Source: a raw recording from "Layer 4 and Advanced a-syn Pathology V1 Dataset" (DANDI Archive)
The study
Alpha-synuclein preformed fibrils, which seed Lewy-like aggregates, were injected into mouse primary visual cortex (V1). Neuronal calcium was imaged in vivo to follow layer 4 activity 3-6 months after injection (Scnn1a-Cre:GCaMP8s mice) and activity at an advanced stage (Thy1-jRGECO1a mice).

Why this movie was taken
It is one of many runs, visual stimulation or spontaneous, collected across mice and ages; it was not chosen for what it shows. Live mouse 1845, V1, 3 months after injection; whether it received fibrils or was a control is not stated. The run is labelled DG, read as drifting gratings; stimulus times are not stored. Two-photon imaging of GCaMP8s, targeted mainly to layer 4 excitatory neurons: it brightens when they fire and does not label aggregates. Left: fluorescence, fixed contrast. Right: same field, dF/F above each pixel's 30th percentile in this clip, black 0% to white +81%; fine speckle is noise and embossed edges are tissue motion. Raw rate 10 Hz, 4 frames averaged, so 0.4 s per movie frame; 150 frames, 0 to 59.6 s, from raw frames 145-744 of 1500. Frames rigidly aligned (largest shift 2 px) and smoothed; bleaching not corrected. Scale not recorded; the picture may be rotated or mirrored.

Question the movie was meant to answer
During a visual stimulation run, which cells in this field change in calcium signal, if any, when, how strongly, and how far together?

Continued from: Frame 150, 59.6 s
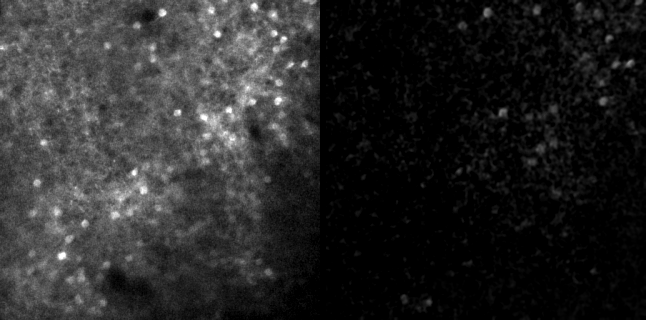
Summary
Layer 4 excitatory neurons receive thalamic and recurrent cortical input, and GCaMP8s brightens as spiking lets calcium in. Over 59.6 s, activity stayed sparse and kept changing hands: different small groups took over near the probable vessel by 7.6 s and again by 20.0 s. Some responses were short, fitting brief bursts. Others lasted seconds or returned in the same neuron: one cell was active from about 16 to 27 s and again, as the anchor, from 42.8 to about 51 s.

Brief broad recruitment of somata and neuropil interrupted this pattern, notably at 11.6, 22.0, 26.4, 34.8, 48.8 and 56.0-56.4 s; the 48.8 s neuropil rise was the widest, over about four fifths of the field. Rises that were mostly neuropil came at 28.8, 32.4 and 52.4 s, and a weaker one-sided recruitment at 59.6 s. Most broad rises collapsed within about 1-2 s, probably as shared input fell. The field was dimmest around 2.8, 18.0-18.8, 33.6 and 59.2 s. Tissue motion exaggerated several changes, most at 22.0 and 34.8 s; the dim periods showed no sign of a large focus change.

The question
The movie answers partly. Individual neurons clearly change: about 44 compact somata rise at least 30% above their surroundings for two frames or more, and about 17 of these reach the +81% display ceiling, so true peaks may be higher. Typically about three are this active at once and at most nine, at 11.6 s. Beyond the shared background, their time courses are almost uncorrelated (mean pairwise correlation about 0.02, close to chance) and no more alike when close together. Neuropil is much more coherent, with a mean correlation of about 0.77 between regions. In other work on layer 2/3, neuropil was likewise far more correlated than cells during gratings (PMC5519560).

Synchrony remains uncertain where motion contributes, and persistently active cells may be partly hidden by their own raised baselines. Without stimulus times, orientation tuning and grating locking cannot be judged. Whole-field fluorescence shows a rhythm near 4 s in five other grating runs' worth of comparison only weakly supported here: four of those compared carry it, a spontaneous run does not, and this clip shows none reliably. Pathology effects cannot be inferred.

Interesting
1. A few neurons rise before broad recruitment, and the same vessel-side neuron is early at 20.8-22.0 and 34.4-34.8 s, yet it follows the 48.8 s peak and is nearly silent at 11.6 s. It could help ignite local recurrent activity, or simply respond sooner to some common inputs. Confidence is moderate for the order, low for cause. Faster imaging over many events, then holographic stimulation or silencing of candidate leaders, would test this.

2. Neuropil and somata separate: at 28.8, 32.4 and 52.4 s neuropil rises widely where few somata join, while at 56.0 s somata near the lower vessel rise where the neuropil increase is smallest. This may mean subthreshold input in one case and selective spiking in the other. Confidence is moderate for the pattern, low for cause, since light delivery or focus could add to whole-field changes. Volumetric imaging with a static red marker, and separate axonal and somatic indicators, would help.

3. Some neurons stay active or reactivate for seconds while neighbours turn over (16-27 and 42.8-51 s in one cell, 28-31, 50.8-53 and 54.8-57 s in another). This could reflect tuning, behavioural state or altered excitability. Confidence is fairly high for the pattern, low for cause. Stimulus-aligned repeats with running and pupil tracking, targeted electrophysiology, and fibril-versus-control comparison would separate these.

